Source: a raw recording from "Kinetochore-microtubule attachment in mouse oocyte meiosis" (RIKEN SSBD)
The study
The authors ask how the stability of attachments between kinetochores and spindle microtubules is regulated in space and time during meiosis I, examining Aurora B/C kinase, PP2A-B56 phosphatase, BubR1, Cdk1 and bivalent stretching.

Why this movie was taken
It is one oocyte from a set comparing mNeonGreen-Nsl1, PP2A-B56ε-mNeonGreen and PP2A-B56ε-mNeonGreen-Nsl1. Nsl1 is a kinetochore protein, so the last fusion was presumably made to target the phosphatase subunit to kinetochores. The file name lists only the two Nsl1 fusions; which one this oocyte expressed is not recorded. Left panel: fusion (green) and H2B-mCherry on chromosomes (magenta), a maximum projection of 17 confocal planes 1.5 µm apart, so depth is lost. Right panel: transmitted light, middle plane only. Each field is 30 µm wide; 60 frames about 15.1 min apart, 0 to 891.3 min from the first frame, whose meiotic stage is not recorded. No treatment time is given. Whole-field jumps are probably re-centring. Images are smoothed, gamma 0.8, with fixed contrast per channel for this movie; bleaching is uncorrected, and a weak channel may show mostly background.

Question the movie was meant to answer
In an oocyte expressing one of these fusions, where is the green signal over time, and how do the chromosomes behave through the recording?

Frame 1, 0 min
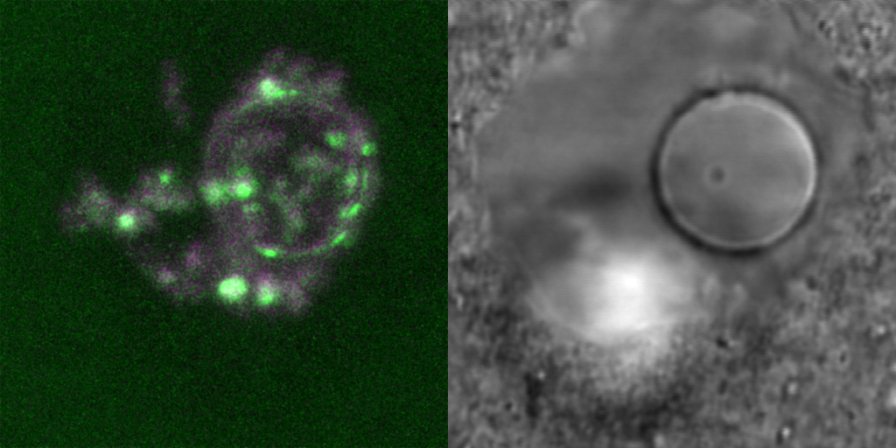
This is a fully grown mouse oocyte still in prophase I arrest, with its germinal vesicle (nucleus) intact. In transmitted light, smooth nucleoplasm is set off from granular cytoplasm, and it holds one large round nucleolus about 10 µm across. H2B-mCherry shows chromatin wrapped around that nucleolus as a rim with clumps and strands trailing off it. A surrounded nucleolus like this is, in other work, typical of oocytes competent to resume meiosis.

The Nsl1 fusion already sits in discrete foci on this chromatin, several flattened against the nucleolar surface. Mouse centromeres cluster in heterochromatin there, so these are probably centromere groups; the largest spots likely hold several. Their number cannot be counted in a projection. The foci do not reveal which fusion is expressed, since Nsl1 should bring either one to kinetochores.

Normally, Cdk1 activation breaks down the nuclear envelope, the 20 bivalents condense, and a spindle assembles without centrioles. Aurora B/C destabilises kinetochore-microtubule attachments, while PP2A-B56, recruited by BubR1, opposes it and helps attachments stabilise as bivalents stretch. If this oocyte carries the phosphatase fusion, the experiment asks whether extra PP2A-B56 at kinetochores alters that timing and chromosome alignment; if it carries Nsl1 alone, it is a control.

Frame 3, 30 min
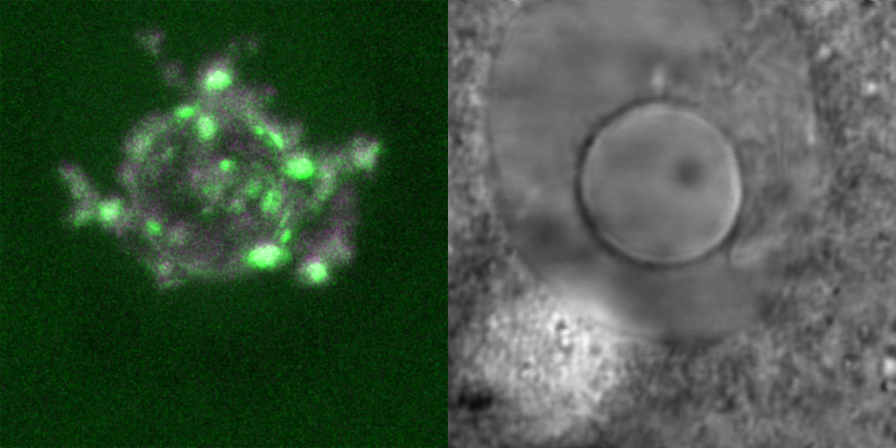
The oocyte remains in prophase I arrest. Its germinal vesicle is still a smooth compartment, roughly 20 µm across and sharply bounded against the granular cytoplasm, and the nucleolus is still round and undiminished. Cdk1 activity has therefore not yet risen enough to break down the envelope and disassemble the nucleolus.

The chromatin and nucleolus have turned or shifted together inside the nucleus, so individual foci cannot be matched with confidence. In other work, cytoplasmic actin and microtubule forces jostle the mouse oocyte nucleus and its contents, which probably explains this movement, though stage drift and refocusing contribute. H2B-mCherry still shows a rim with trailing arms, without separate bivalents.

The Nsl1 fusion keeps to its chromatin foci, which look brighter and larger by 30 min. The fusion may still be accumulating at centromeres, probably from injected mRNA, but foci overlapping in projection or moving into better focus could also brighten them. No spindle attachments exist yet for a kinetochore-targeted phosphatase to influence.

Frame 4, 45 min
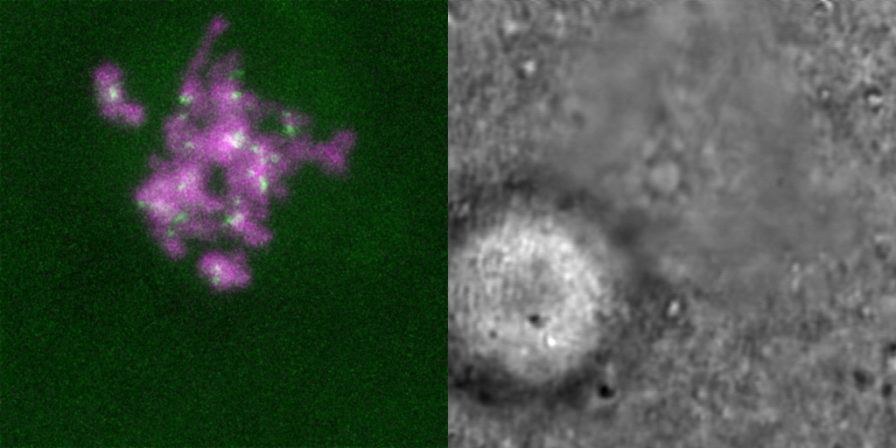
The oocyte has resumed meiosis: between 30 and 45 min its germinal vesicle broke down and the large nucleolus disassembled, leaving an organelle-poor zone without a sharp border. Cdk1 activity has presumably crossed the threshold for dismantling lamina and nucleolus. This sets germinal vesicle breakdown as the clock for later events. The bright granular disc nearby is not the nucleolus; it already lay outside the nucleus at 30 min and may be an out-of-focus oil droplet.

Losing their nucleolar scaffold, the chromosomes have condensed into thick, crowded bodies with much stronger H2B-mCherry signal; a few stand apart, but most bivalents cannot be resolved. The Nsl1 fusion stays on them as smaller, dimmer foci, so the large centromere clusters have probably separated. Some fusion may also have left or diluted into the cytoplasm. The 30-min brightening therefore did not persist, weakening the accumulation idea. Microtubules are unlabelled, so attachment cannot be judged.

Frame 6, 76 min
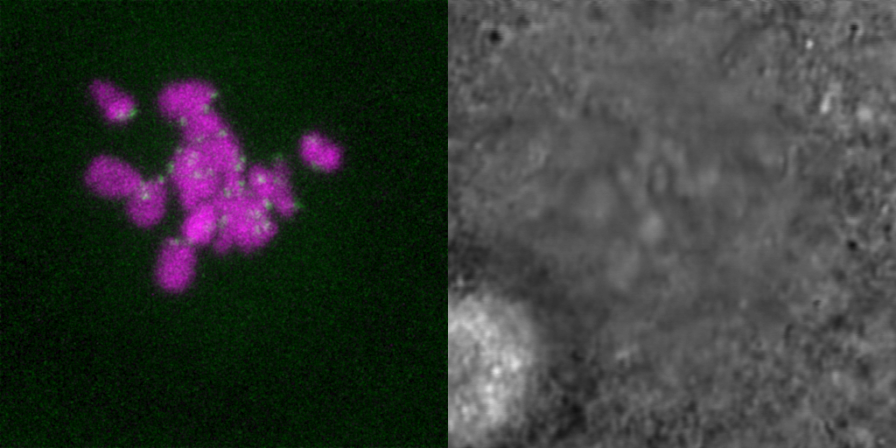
Chromosome condensation runs nearly to completion here, while the oocyte enters early prometaphase. By 60 min the stringy chromatin has become thick rods and loops, including a clear open ring, probably a bivalent whose homologues are joined by crossovers toward both ends. By 76 min these have shortened into smooth, compact bodies, several separated from a crowded central mass. Condensin loading driven by Cdk1 probably underlies this, as in other work. The 20 bivalents still cannot be counted.

The Nsl1 fusion has resolved into small puncta on chromosome surfaces, as expected once individual kinetochores separate. On several outlying bivalents they sit at the end facing the central mass, perhaps because microtubules growing there capture kinetochores and push arms outward; overlap in projection could mislead. Diffuse fusion signal drops by about 40% in the single step from 60 to 76 min, evenly across the field, and the faint H2B background falls with it. A drop that abrupt suits a change in imaging depth better than dilution, turnover or bleaching of the fusion.

No plate or spindle axis is visible, and the organelle-poor zone persists. It is too early to judge an effect of extra phosphatase.

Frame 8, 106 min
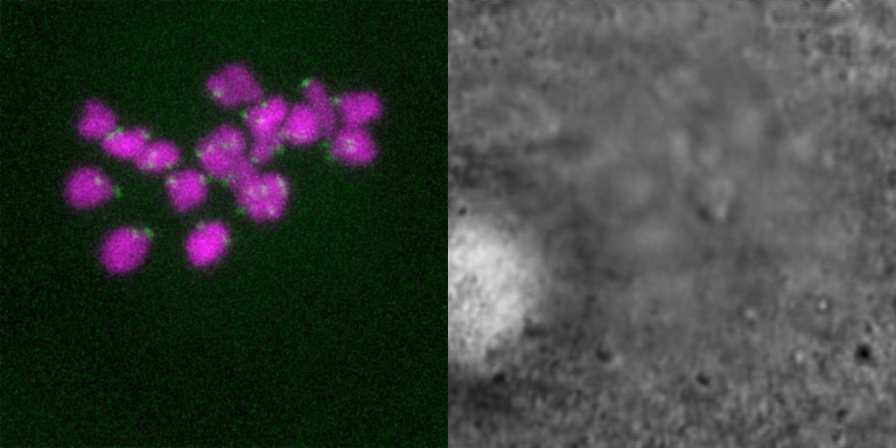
The oocyte is in early prometaphase and its bivalents are individualising. The crowded central mass loosens by 91 min, and by 106 min it has opened into a scattered, elongated group of roughly 15 separable bodies; overlap probably hides the rest of the 20. In other work, a growing microtubule ball spreads mouse bivalents over its surface at this stage, pushing arms outward before a belt forms. That fits here, although the spindle is unlabelled.

The Nsl1 fusion supports this reading: on several outlying bivalents, including those along the lower-left edge, its puncta sit at or just beyond the end facing the group's interior. This inward bias has now lasted three frames, strengthening the earlier suggestion. Some bivalents carry two puncta on the same side rather than at opposite ends, and their bodies remain compact, so homologous kinetochores do not yet appear bi-oriented or pulled apart. Without that stretching, stable attachments are unlikely to be widespread, and nothing yet distinguishes the two fusions.

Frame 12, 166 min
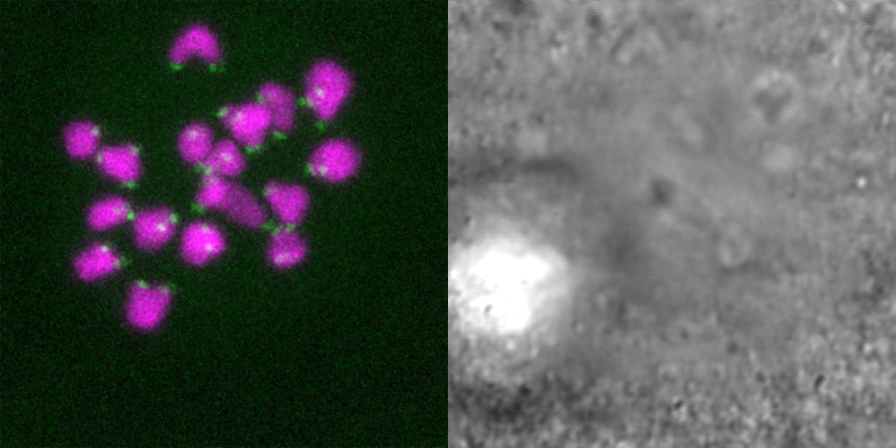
The bivalents are still spreading in prometaphase, about two hours after germinal vesicle breakdown, and have not formed a plate. Their elongated group has broadened from about 14 to 18 µm across its short dimension while its length stays near 23 µm, and about 18 bodies can now be told apart, although some still overlap near the centre. A growing microtubule ball probably drives this, with kinetochores engaged on its surface and arms pushed outward. A belt viewed face-on could look similar, and depth is lost.

One outlying bivalent shows this geometry best. It was a bar at 121 min, with Nsl1-fusion puncta about 3 µm apart near its two ends, and bent into an arch by 136 min. At 166 min the puncta mark both tips, about 2.5 µm apart and facing the group, with the arms bowed away. Its kinetochores have therefore not been drawn further apart; the arms have bent outward around them, which fits pushing on the arms rather than bipolar pulling. A central bivalent appears elongated by 151 min with puncta near its ends, possibly early stretching, but most bodies remain compact. Widespread bi-orientation is not evident, and the fusion remains in discrete kinetochore-like puncta.

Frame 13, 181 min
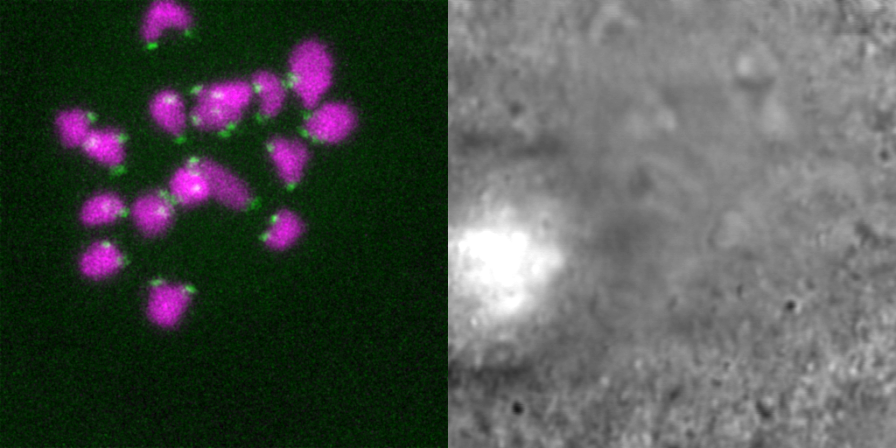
The oocyte is still in prometaphase, and its bivalents are rearranging rather than aligning. Between 166 and 181 min the crowded centre opens as at least one central body joins the cluster above it, leaving clear gaps between an outer arc and a few inner bivalents. No plate forms. Kinetochores sliding over a growing microtubule mass could explain this, but projection hides movement in depth.

Kinetochore pulling is now suggested on more bivalents. A formerly round one has become a teardrop, with an Nsl1-fusion punctum just beyond its narrow tip and another near its opposite end. Tilting could produce the same shape. The long central bivalent remains extended, with puncta near both ends about 5 µm apart, supporting early stretching, although a bright neighbour overlaps one end. The outlying arch has not stretched further, and several peripheral bivalents still carry both puncta on their inward side. Tension is therefore probably uneven, and bi-orientation incomplete. The fusion stays at kinetochores without clear enrichment elsewhere.

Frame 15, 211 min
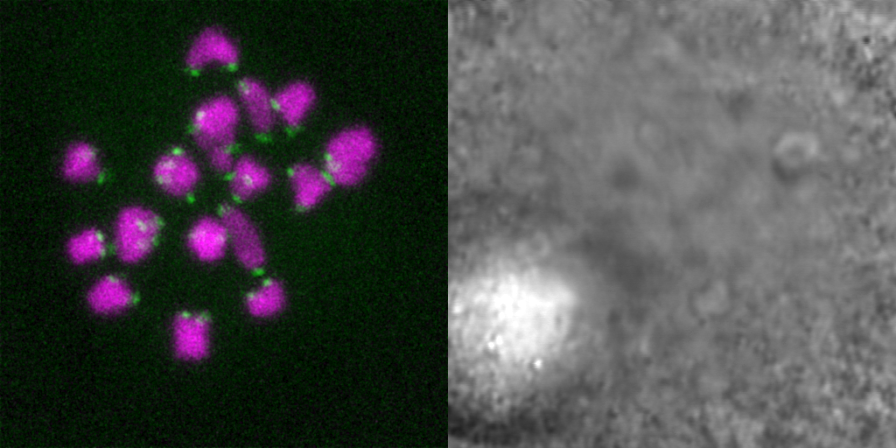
The oocyte remains in prometaphase, and its bivalents are redistributing within a group that has stopped spreading (about 20 µm each way). Crowded bodies in the upper centre separate by 211 min, leaving about 17 distinguishable, but no plate or spindle axis emerges.

Stretching looks firmer on a few bivalents. The long central one has come clear of its bright neighbour and keeps an Nsl1-fusion punctum at each end, still about 5 µm apart, so overlap did not create its length. A second bivalent nearby lengthens, its puncta moving from roughly 2.5 to 3.7 µm apart, probably through opposed kinetochore pulling, though tilting into the image plane would look similar. The teardrop has become blunter with no wider punctum spacing, so its shape was not the start of steady stretching.

The arch is unchanged and several peripheral bivalents still turn both puncta inward, so bi-orientation remains patchy. The fusion stays at kinetochores, and nothing yet indicates whether it carries the phosphatase.

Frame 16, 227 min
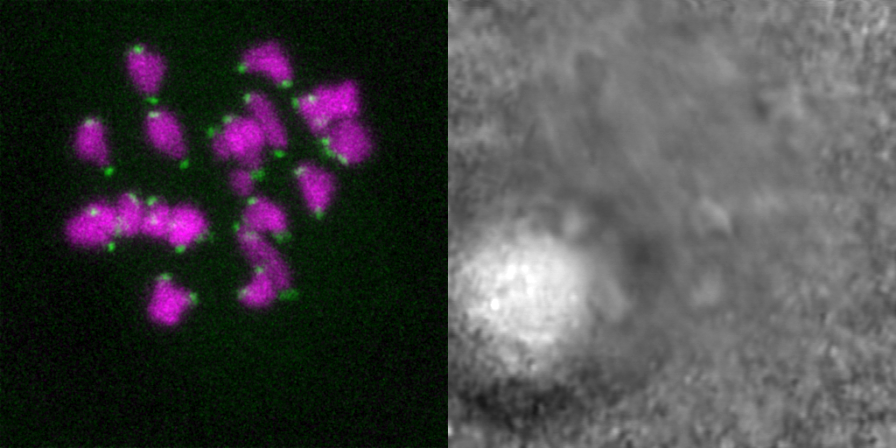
The oocyte is still in prometaphase, but its bivalents now begin to share an axis, the first sign that the microtubule mass is probably becoming bipolar. At least six are oval or elongated along similar tilted directions, each with Nsl1-fusion puncta at or just beyond opposite ends, roughly 3 to 5 µm apart. They include several on the left side of the group, where bodies were rounder or turned both puncta inward at 211 min. Opposed kinetochore pulling explains narrow bodies and parallel tilts better than chance tilting of individual bivalents, although microtubules remain unlabelled.

Four bodies on the left have gathered into a short row lying across this axis, with puncta above and below it. This may be the start of alignment, but projection could line up bivalents at different depths. The rest stay scattered, and the arch, the lowest bivalent and some right-hand ones still show inward-facing puncta. Bi-orientation is therefore spreading but incomplete, about three hours after germinal vesicle breakdown.

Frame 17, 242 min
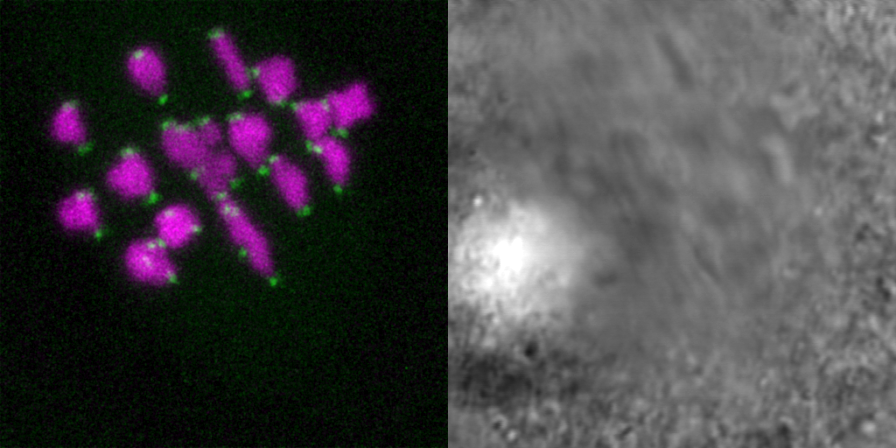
Bipolar tension is spreading through the chromosome set. Most separable bivalents now share one tilted axis, with Nsl1-fusion puncta at or just beyond opposite ends. The spindle is therefore probably bipolar, with its poles along that axis and homologous kinetochores pulled toward opposite poles. Some rounded bodies on the left have narrowed on one side toward a punctum, as expected if pulling deforms the chromatin.

The load is uneven. One rod spans nearly 7 µm between its end puncta and another about 4.5 µm, while many others stay plump. Faint streaks match both rods in transmitted light, supporting real elongation near the middle plane. A side punctum on the longer rod, however, leaves open an overlap of two bivalents.

Congression has barely begun: the group narrows along the axis only from roughly 20 to 18 µm, and no plate forms. The four-body row has dispersed, so it was transient or a projection effect, not early alignment. The fusion stays kinetochore-bound, its identity still undetermined.

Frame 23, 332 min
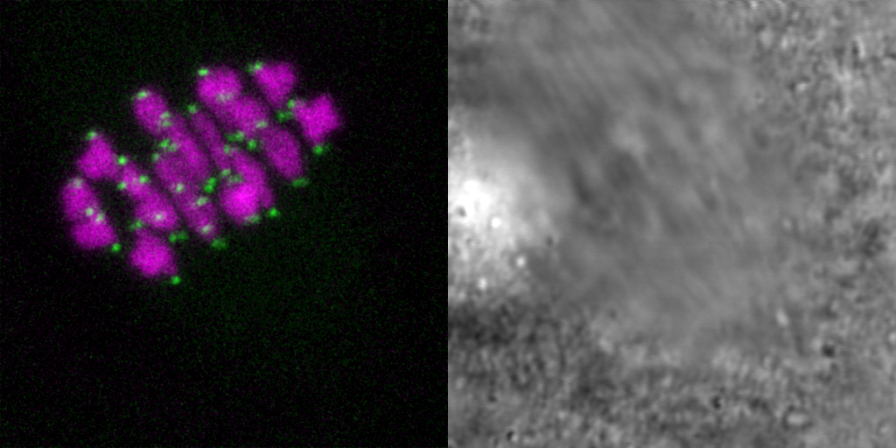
The oocyte is gathering its bivalents toward the spindle equator, about five hours after germinal vesicle breakdown. They now form a broad band roughly 20 µm long and 12 µm deep, lying across the shared bivalent axis. Progress was uneven: the group drew together by 257 min, reopened by 272-287 min, then closed between 302 and 332 min as outlying bivalents, including one far out on the upper side, moved in. Balanced pulling on attached homologues, probably with motors pushing the arms, would bring this about.

Nsl1-fusion puncta lie at opposite ends of most separable bivalents, and fine parallel streaks in transmitted light follow the same axis, strengthening the case for a bipolar spindle. Central bivalents are slimmer and dimmer, several outer ones plump, so stretching remains unequal. The 7 µm rod cannot be followed into the crowd and may have been two overlapping bivalents.

Kinetochores have meanwhile loaded more fusion: their puncta are about a third brighter than at 242 min and about twice as bright as at 76 min, although chromosomal H2B has not brightened. The diffuse pool has dropped to a third or less of its 76-min level; bleaching or imaging depth could explain that fall, but neither would brighten puncta. The band is still ragged and no homologue set is segregating.

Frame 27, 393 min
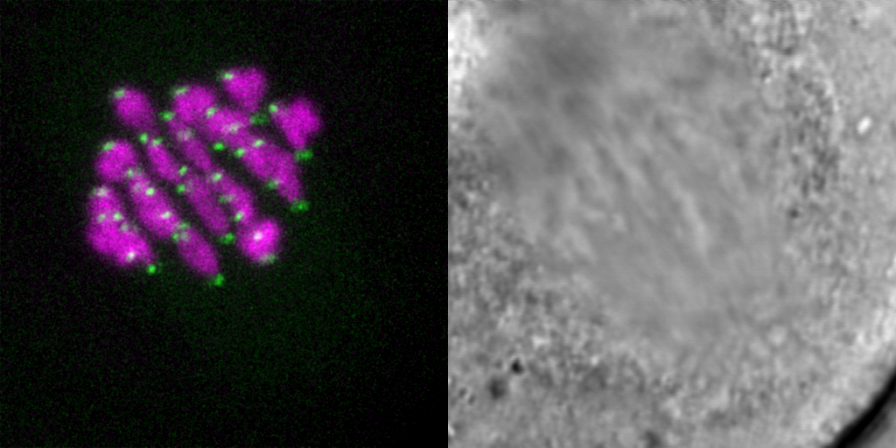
The oocyte keeps its bivalents bi-oriented but does not tighten them into a plate, now nearly six hours after germinal vesicle breakdown. The group opens and crowds by turns, then resolves by 393 min into parallel rods spread over about 14 µm along the spindle axis. Several lie end to end in files, so some bivalents probably sit nearer one pole, although projection could stack those at different depths. The band closing seen at 332 min was therefore not the start of steady tightening.

Opposed kinetochore pulling persists: slim central bivalents keep Nsl1-fusion puncta at opposite ends, often 4-4.5 µm apart. Outer bivalents stay plumper, so stretching is still uneven.

The spindle may also be migrating. The bright cytoplasmic disc recedes steadily relative to the chromosomes, and the oocyte edge appears about 15 µm beyond them, roughly along the spindle axis. In other work, actin drives this movement; oocyte rotation or refocusing could contribute. Homologues have not separated, and the fusion remains at kinetochores.

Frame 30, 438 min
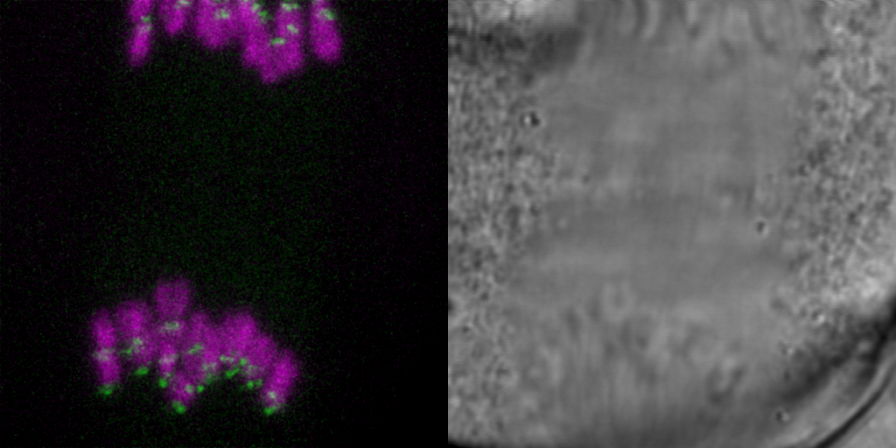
The oocyte has entered anaphase I: between 423 and 438 min, about 6.5 hours after germinal vesicle breakdown, its homologues separated into two sets. The set best in view carries Nsl1-fusion puncta mostly along its outward edge, with chromosome arms trailing toward the midzone, as expected if kinetochores lead poleward. Presumably APC/C activation freed separase to cleave arm cohesin, while protected centromeric cohesin kept sister chromatids paired.

Beforehand the spindle axis turned by about 20-30°, and the bivalents closed from about 14 to 11 µm along it, still in ragged tiers, so anaphase did not wait for a thin plate. The cleared gap is now about 13 µm, with no chromosome stranded in it. One chromosome trails the visible set slightly; the other set is cut off, so equal partition cannot be checked. The nearer set approaches the cortex, supporting spindle migration.

The puncta dim by about a third in this step, more than H2B does, so kinetochores may be shedding fusion, though changed depth contributes. Between the sets the fusion forms only a faint haze filling the spindle zone, no bright band. In other cells PP2A-B56 may be redirected to KIF4A at the anaphase central spindle [PMC12357305], and two dimmer oocytes of this set do show a bright midzone band. Its absence here leans toward Nsl1 alone, without proving it.

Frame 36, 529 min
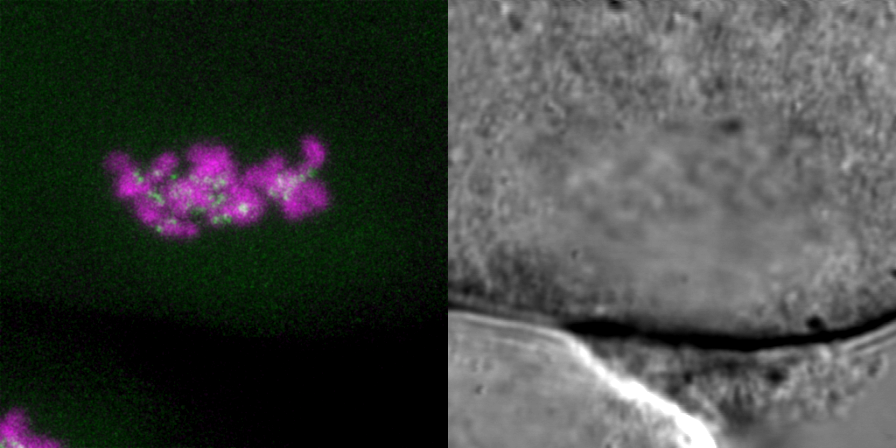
The oocyte finishes meiosis I by extruding a polar body, then enters meiosis II without rebuilding a nucleus. By 453 min a new boundary lies between the two separated sets; the set nearer the cortex ends up in the polar body.

The retained chromosomes form a compact clump about 8-9 µm wide from 468 to 499 min, inward of an organelle-poor zone that probably holds the midzone remnant of the anaphase spindle. At 514 min they lengthen into a bar, and by 529 min loosen across about 15 µm, with Nsl1-fusion puncta inside and several arms pointing outward. Cdk1 activity has probably risen again, and new microtubules are probably engaging paired sister kinetochores. Once the chromosomes loosen, the puncta are roughly 40% dimmer than before anaphase at similar H2B brightness, perhaps because sister kinetochores begin to resolve or less fusion is held there.

The diffuse fusion is concentrated in that organelle-poor zone and builds up from 483 min, severalfold by 529 min, probably through new synthesis, with imaging depth contributing. A small bright fusion body near the division boundary from 453 to 514 min lies off the line joining the sets; it could be midbody material, an aggregate or debris.

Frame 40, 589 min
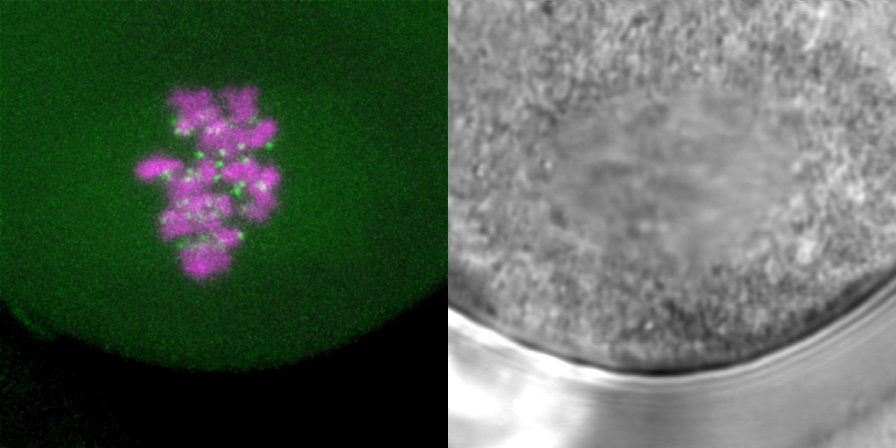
The oocyte is gathering its chromosomes toward the equator of a forming meiosis II spindle. By 544 min they scatter over about 16 µm, many as rods lying along one tilted axis; transmitted light shows faint streaks on that axis in an organelle-poor zone, so the unlabelled spindle is probably already bipolar. They stay dispersed through 574 min, with a straggler toward one end at 559 min and toward the other at 574 min. By 589 min they draw into a ragged band about 13 µm long and 8-10 µm deep across the streaks, with one chromosome protruding. Motors and balanced pulling on sister kinetochores probably drive this congression, though spindle tilt may contribute.

Nsl1-fusion puncta concentrate inside the group or on chromosome ends facing it, while arms point outward. Some are closely paired, possibly sister kinetochores, but bi-orientation is unproven.

Diffuse fusion signal rises throughout the cytoplasm, sharply by 589 min, without matching brightening of the puncta. New synthesis is possible; changed imaging depth could contribute. The fusion's identity remains unresolved.

